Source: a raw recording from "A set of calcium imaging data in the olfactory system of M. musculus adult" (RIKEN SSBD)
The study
The authors image GCaMP (brighter when calcium rises) by two-photon microscopy in living mice, in sensory neurons, their axon terminals and mitral/tufted cells, and compare activity during nasal airflow and during odors at several dilutions.

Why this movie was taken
It is one of many trials pairing guaiacol 1:1000 or acetophenone 1:100 with periodic or continuous airflow. Here it is acetophenone 1:100 with continuous airflow (read from file labels; the odor itself may be pulsed). The signal is inferred to come from mitral/tufted cell dendrites in glomeruli of the olfactory bulb. Both panels show the same 509 x 24 µm strip, about 0.66 µm per displayed pixel. Top: fluorescence, fixed contrast. Bottom: dF/F against the mean of 47-52 s, blurred by 4 µm: black no change, red +30%, yellow +80%, white +150% or more, blue -25%, cyan -50%. Frames are 0.106 s apart, each the mean of 3 scans, from 47.0 to 68.8 s of a 76 s recording. Odor onset is not recorded; about 54 s is inferred from other trials. No motion or bleaching correction; no clock or breathing trace.

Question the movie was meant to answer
Does fluorescence along the strip change around the odor under continuous airflow, where, in which direction, and with what time course?

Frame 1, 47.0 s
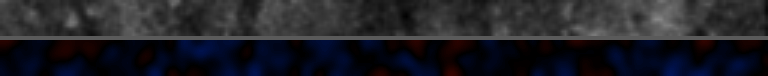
The strip probably crosses several glomeruli of the olfactory bulb, where the apical dendrite tufts of mitral and tufted cells receive glutamate from sensory axons. In mice, each glomerulus collects axons from sensory neurons sharing one odorant receptor and is typically 50-100 µm wide, so 509 µm could span about five or more. Local interneurons inhibit both the axon terminals and the tufts, so an odor can either raise or lower mitral/tufted activity. GCaMP reports the calcium that enters the dendrites with spikes and synaptic input.

Other work shows that sensory neurons also respond to airflow itself, and that inhalation normally paces the bulb. Continuous airflow should weaken that pacing, so this trial asks how glomeruli handle acetophenone without a strong rhythmic drive.

The dendrites now appear to be at baseline, before the inferred odor time. Resting GCaMP is uneven, with brighter patches separated by darker gaps that may be tufts and the spaces between them, though no glomerular border is certain. Against the 47-52 s mean, small weak increases and decreases lie scattered along the strip, and no glomerulus-sized region stands out. This looks like detector noise, perhaps with some spontaneous activity; one frame cannot separate them.

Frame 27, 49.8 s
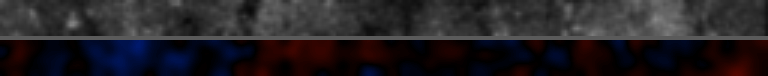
The dendrites remain at baseline: no glomerulus-sized region rises or falls and then stays changed over these 2.8 s. The resting bright patches and dark gaps keep their places, so the same tufts probably stay in the imaging plane.

The fluctuations are not all fine grain, however. A stretch about 60 µm wide, toward the end with the small bright spot, goes weakly above its mean at 49.3 s, and much of it is below by 49.8 s. Mitral and tufted cells of one glomerulus share sensory input and are coupled through their tufts, so their spontaneous calcium signals could rise and fall together like this. Slight tissue movement from breathing or heartbeat, or noise smoothed by the blur, could do the same, and a single brief swing cannot decide between them. The weak drifts elsewhere do not repeat in one place either. An odor response should therefore be larger than these swings, or last longer in one region.

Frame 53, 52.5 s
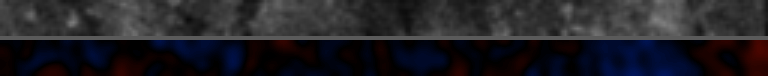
The dendrites are still at baseline, but two neighbouring regions probably show brief bursts of spontaneous activity. At 51.1 s a stretch about 40 µm wide, next to a dark gap, rises to roughly +5-10%; it is near or below its mean at 50.7 s and back near it by 51.2 s. At 51.3 s the adjoining stretch nearer the bright spot, also about 40 µm wide, rises more, to roughly +15%, and is near its mean again by 51.6 s. One brightens without the other, which fits two glomeruli whose mitral and tufted cells each fired together, perhaps on a chance burst of receptor input. A small local tissue shift could contribute, although the bright spot nearby stays in place.

The brightest patch, about 65 µm wide, falls weakly below its mean at 52.1 and 52.5 s after being partly above it at 51.6 s. That could be a lull or the start of inhibition, but the stretch that dipped at 49.8 s also stayed low at 50.2 s and recovered by 50.7 s, so this dip is not yet distinguishable from baseline drift.

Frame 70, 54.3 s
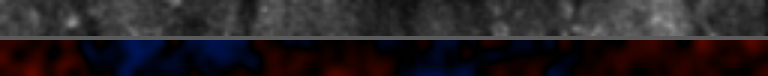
The mitral/tufted dendrites show no clear odor response yet, although weak increases appear around the inferred odor time. At 54.0 s a central stretch about 95 µm wide, ending sharply at a dark gap, rises slightly above its mean and is still there at 54.3 s. The brightest patch and both ends of the strip have joined it by then, while the stretch between the bright spot and that gap is below its mean. Early excitation with neighbouring inhibition could give this pattern, but each change is only about 3-5%, no larger than baseline swings.

The stretch near the bright spot rises to about +5-10% at 52.8 s, returns near its mean by 53.1 s, and is lowest, nearly 10% below it, at 53.6 s. This may be another spontaneous burst shared within a glomerulus, followed by a lull, because the neighbouring stretch beside the dark gap does not rise with it. The brightest patch recovers by 52.8 s, so its earlier dip was not the start of lasting inhibition.

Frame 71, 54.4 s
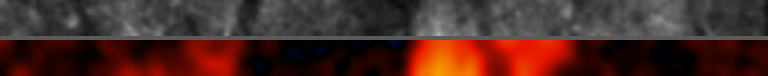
Mitral and tufted cells in probably two neighbouring glomeruli have abruptly become active, the first change clearly larger than the baseline swings. Within about 0.1 s, a stretch about 50 µm wide beside the central dark gap goes from slightly below its mean to roughly +45%, with a core near +60%, and an adjoining stretch of similar width reaches about +30%. The weaker seam between them and the sharp edge at the gap fit separate tufts, each driven by its own receptor type. So fast a rise suggests a synchronous burst, probably as acetophenone-activated axons release glutamate; the timing matches the inferred onset. A stretch between the bright spot and the other dark gap, strongest beside that gap, rises weakly to about +20%.

The weak increases in the central stretch and brightest patch at 54.3 s have mostly faded, so they were probably not the start of this response. The brightest patch also holds its position through the rise, so a shift of the tissue is an unlikely cause; persistence in the same regions would favour odor-driven activity.

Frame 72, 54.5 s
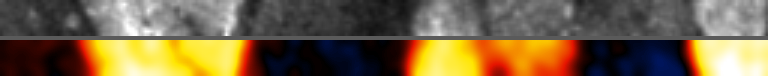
Acetophenone has now probably recruited mitral and tufted cells in several glomeruli. In about 0.1 s, the roughly 110 µm stretch beside the bright spot goes from at most +25% to about +80-120%. A region of at least 50 µm, cut off by the far end of the strip, jumps from near its mean to about +130-150%. The first-responding pair keeps climbing, to about +80-90% beside the gap and +50-60% in its neighbour, so these tufts led but are no longer the strongest. Different receptor sensitivities or local inhibition could set such differences in latency and strength.

The sharp borders and simultaneous rises in separate regions make tissue movement an unlikely main cause. A thin weaker seam in the 110 µm stretch could separate two tufts.

The central stretch and the brightest resting patch, which fills the space between the first pair and the end region, do not join in. The brightest patch slips a few percent below its mean, while the central stretch stays within about 2% of it. Neither change exceeds baseline swings, so inhibition by the active glomeruli is possible but not shown.

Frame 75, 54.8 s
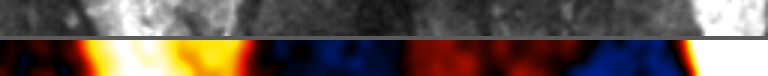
Acetophenone-activated glomeruli are splitting into brief and sustained responders. Mitral and tufted cells in the first-responding pair fall steadily from about +85-90% and +50% to roughly +15% and +10% in 0.3 s. That is about as fast as many GCaMP versions can report, so their burst probably stopped almost at once. Periglomerular or other local interneurons could have cut it off. Adaptation of the sensory neurons seems less likely this quickly.

The end region meanwhile passes +150% by 54.6 s and stays there, so its true peak is hidden by the scale. In the 110 µm stretch, the half nearer the bright spot climbs to around +130%, with a core of +150% or more, while the other half slips to about +60-85%. Their different courses support two tufts there.

The brightest patch, between the pair and the end region, now sits about 10% below its mean for three frames running, while the central stretch is only 3-4% down. The patch's dip is deeper than most baseline swings and lies beside the strongest responders, so lateral inhibition is plausible, but it remains small and brief.

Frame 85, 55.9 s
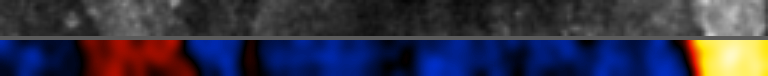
Acetophenone-driven excitation is fading glomerulus by glomerulus, and most of the strip now sits about 10% below its resting level. In the 110 µm stretch, the half nearer the bright spot declines smoothly from about +130% to +15%. The other half falls from about +75% through baseline by 55.6 s to roughly -12%, further evidence for two tufts. GCaMP decay alone could bring the signal back to baseline but not below it, so mitral and tufted cells there are probably less active than at rest. The first-responding pair also undershoots to about -10%.

Periglomerular and other interneurons may still be inhibiting these cells, although a small focal shift could add to so widespread a dip. The end region lasts longest, and not smoothly: it drops below +150%, reaches about +85% at 55.8 s and is back to +110% at 55.9 s, so its dendrites have probably begun a new burst on renewed receptor input.

The brightest patch rose briefly, about 5% above its mean, at 55.0 s before dipping again, so any lateral inhibition there is not steady.

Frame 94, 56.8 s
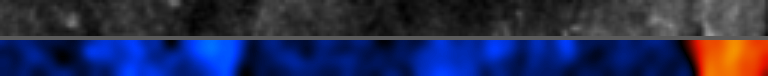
Acetophenone-driven mitral/tufted cells are passing from excitation into suppression in most glomeruli, while the end region keeps firing in bursts. In the 110 µm stretch, the tuft nearer the bright spot falls from about +15% through its resting level around 56.2-56.3 s to about -20%. Its neighbour, already below rest, deepens to roughly -25 to -30%. The first-responding tuft beside the central gap reaches about -17%, while the central stretch, which never clearly responded, is only about 10% down.

This favours feedback within each active glomerulus, probably from periglomerular cells that inhibit tufts or axon terminals, over one uniform inhibition. Intrinsic after-hyperpolarization could contribute. A focal shift or bleaching fits this selective pattern poorly, though either could add to the weak general dip.

The end region peaks near +140% at 56.0 s, falls to about +40% by 56.4 s, climbs again to nearly +100% at 56.6 s and is down to about +45% by 56.8 s. Two bursts 0.6 s apart, with so large a swing, fit pulsed receptor input; 0.6 s is the artificial sniff interval in this study's periodic trials, so the odor itself may be arriving in pulses. The brightest patch next to it does not swing with these bursts, so movement is an unlikely cause.

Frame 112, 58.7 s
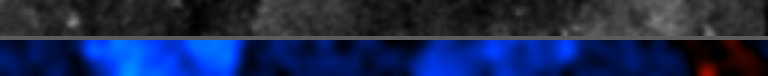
The most persistent acetophenone responders now fall toward rest in regular pulses, while the glomeruli that fired earlier stay suppressed. Mitral and tufted cells in the end region burst every 0.6 s, peaking near +60% at 57.3 s, +35% at 57.8 s and +33% at 58.4 s, and sinking between bursts to about +20%, +12%, +4% and, by 58.7 s, nearly baseline. Each pulse is weaker than or about equal to the last, as if the receptor input were adapting or inhibition were building.

The interval matches the artificial sniff used in this study's periodic trials, so acetophenone probably reaches the nose in pulses even though the airflow is called continuous. The animal's own breathing could also pace the odor, although no such rhythm showed before the response. The never-excited central stretch and the end near the bright spot swing weakly in step, between about -3 and -12%, so they share a small part of this drive. The brightest patch, right beside the end region, does not, which argues against movement. The bright process at the border of the end region pulses with it, as a dendrite of the same glomerulus would.

The suppression is much steadier. In the 110 µm stretch, the tuft nearer the bright spot deepens to nearly -30%, matching its neighbour, and the first-responding pair holds near -15 to -20%.

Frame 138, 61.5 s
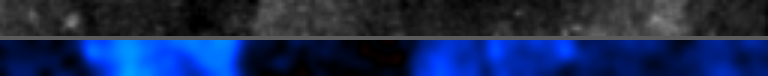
Acetophenone-driven excitation ends abruptly, probably because the odor stops. Mitral and tufted cells in the end region give three more bursts on the same 0.6 s beat, about +32% at 59.1 s, +12% at 59.7 s and +18% at 60.2 s. The beat then stops, there and in the central stretch, about 6 s after the first response. Their calcium falls through rest near 60.5 s to about -10% by 60.9 s and stays there, so this glomerulus also undershoots, more weakly than the others.

As the beat stops, the brightest patch beside the end region rises from about 10% below its mean to about +5% at 60.6 s and sinks back by 61.4 s. Its cells may be released for a moment from inhibition by their neighbour, or may rebound at odor offset. The rise is small and comes once, so this is a guess.

The earlier responders do not recover. The 110 µm stretch holds near -30 to -40%, and the first-responding pair near -15 to -25%. The never-excited central stretch, meanwhile, drifts back almost to rest, so bleaching or a uniform focal shift cannot explain the suppression.

Suppression lasting over 5 s is long for after-hyperpolarization alone. Local interneurons may keep inhibiting these tufts, or their sensory neurons may have adapted and lost airflow-driven input.

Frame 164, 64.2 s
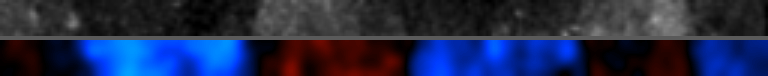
Mitral and tufted cells now divide by their response history: glomeruli that acetophenone excited stay suppressed, while those it did not clearly excite return to rest or slightly above it. The central stretch climbs gradually from near its mean to about +5-7%, and the brightest patch, beside the end region, goes from about -8% through rest near 62.6 s to about +2-5%. The end near the bright spot also recovers, but only flickers around rest.

The suppressed tufts barely change: the 110 µm stretch holds near -30 to -40% and the first-responding pair near -15 to -25%. The end region stays near -13%, so its fall below rest was a real undershoot, though shallower. These tufts have also gone quiet. In the 110 µm stretch, the frame-to-frame swings of about 3% seen before the odor are down to under 1%, while the central stretch still swings by about 2%. That fits a loss of spontaneous firing better than a tissue shift, probably from adapted sensory input or local interneuron inhibition within each glomerulus.

The unexcited glomeruli may be released from weak inhibition or receiving more airflow-driven input, but a slow focal shift could also produce such small rises.

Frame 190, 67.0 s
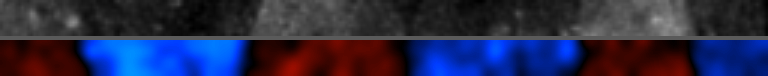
Mitral and tufted cells stay in the same two groups, with no clear recovery about 12-13 s after the response began. The 110 µm stretch holds near -30 to -40%, the first-responding pair near -10 to -25% and the end region near -10 to -15%, with borders that barely move. A fall this deep means these tufts carried appreciable calcium before the odor, probably from spontaneous or airflow-driven firing that is now reduced. Adapted receptor input or continuing local inhibition could both do this, and calcium in the dendrites alone cannot separate them.

Tufts that acetophenone did not clearly excite keep fluctuating. The central stretch drops from about +10% to rest at 65.6 s and is back by 66.0 s, while the brightest patch is raised at 65.6 s and weaker at 66.0 s. Such opposite swings argue against one uniform focal shift, but they are baseline-sized. The end near the bright spot now sits about 5-10% above rest more often than not, a weak rise that may be rebound or drift.

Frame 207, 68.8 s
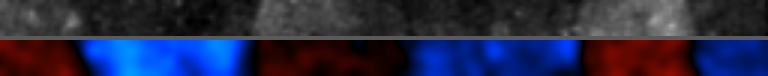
The glomeruli that acetophenone excited are still suppressed about 14 s after their response began, though the first-responding pair may be starting to recover. The 110 µm stretch stays near -30 to -40% and the end region near -10%. The pair rises slightly, from about -18% and -16% to -14% in both tufts, which is small but more than their recent frame-to-frame swings. The deeper spots within these tufts keep their places, so the low calcium is a steady state rather than a series of dips. A small fixed shift in tissue position since baseline could account for some of those spots, but hardly for whole tufts.

The unexcited central stretch and brightest patch flicker between rest and about +15%, largely independently of each other, with no trend.

Under continuous airflow, then, these glomeruli answered with excitation of differing latency and duration, followed by suppression that outlasted the last odor-locked burst by more than 8 s. The strongest late suppression is not in the end region, which stayed excited longest, so its depth does not simply follow response duration. Adapted receptor input and local inhibition both remain possible, and full recovery lies beyond the recording shown.

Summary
In each glomerulus, sensory axons expressing one odorant receptor excite mitral/tufted tufts, while local interneurons can inhibit both axon terminals and output cells (PMC6565375). From 47 to 54.3 s, the dendrites, identified as mitral/tufted by inference, showed only small swings. At 54.4 s two adjoining, probably glomerular stretches beside the central gap became active. By 54.5 s the 110 µm stretch near the bright spot and the end region had joined them. The first pair was back near rest within about 0.5 s, and the 110 µm stretch within about 1-2 s. The end region exceeded +150% and then burst every 0.6 s, mostly ever more weakly, until a last burst at 60.2 s. The excited territories went below baseline: the 110 µm stretch to about -30 to -40%, the pair to about -15 to -25% and the end region to about -10 to -15%. They also lost their spontaneous swings and stayed low to 68.8 s, with only a slight late rise in the pair. The central stretch and brightest patch, never clearly excited, dipped about 10% during the response and then returned to rest or slightly above. Adapted receptor input or continuing local inhibition could explain the suppression.

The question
The movie answers most of it. Fluorescence rises sharply in several regions at 54.4-54.5 s and fades over anything from half a second (first pair) to about 6 s (end region, in pulses). A decrease follows in the same regions, beginning at 55-56 s in the early responders and after 60.5 s in the end region, and is still present at 68.8 s. The central stretch and brightest patch show no clear excitation. Odor times were not recorded; the 0.6 s beat, present only from the response to 60.3 s, suggests a pulsed odor lasting about 6 s. A second acetophenone trial with continuous airflow repeats the regions, the order, the beat and the suppression. The end region's peak exceeds the scale, and the percentages probably understate true changes because the detector offset was not subtracted.

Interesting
1. Lasting suppression is confined to glomeruli that acetophenone excited, yet firing alone does not cause it. In a guaiacol trial with continuous airflow, the first-responding pair fired ten strong bursts and returned to rest. In an acetophenone trial with periodic airflow, the same pair pulsed with the airflow beforehand, lost that rhythm at the odor and fell to about -30 to -40%. Acetophenone may therefore remove the pair's airflow-driven input, by adapting or blocking its sensory neurons, or it may recruit stronger inhibition. Confidence in the pattern is high, in the cause low. Imaging sensory terminals and mitral/tufted tufts together, then blocking GABA receptors locally, could separate them.

2. Suppression depth does not follow excitation duration: the end region stayed active longest but ended only about 10-15% down, against 30-40% in the 110 µm stretch. The ranking also holds for the absolute loss of brightness, so the unsubtracted offset does not create it. Glomeruli may differ in inhibition or in resting, airflow-driven activity. Confidence is moderate, because the strip's edge cuts the end region off. Switching the airflow off before the odor would measure that tonic activity.

3. The end region's excitation comes in bursts 0.6 s apart despite continuous airflow, and the central stretch swings weakly in step. The odor is probably delivered in pulses at the artificial sniff interval; breathing is less likely, since the beat is the same in trials with either odor and absent before and after. Tissue movement is unlikely, because the adjacent brightest patch does not share the beat. In rats, continuous airflow alone imposed no slow rhythm on the bulb (PMC3027679). Recording odor concentration and respiration at the nose would settle it.

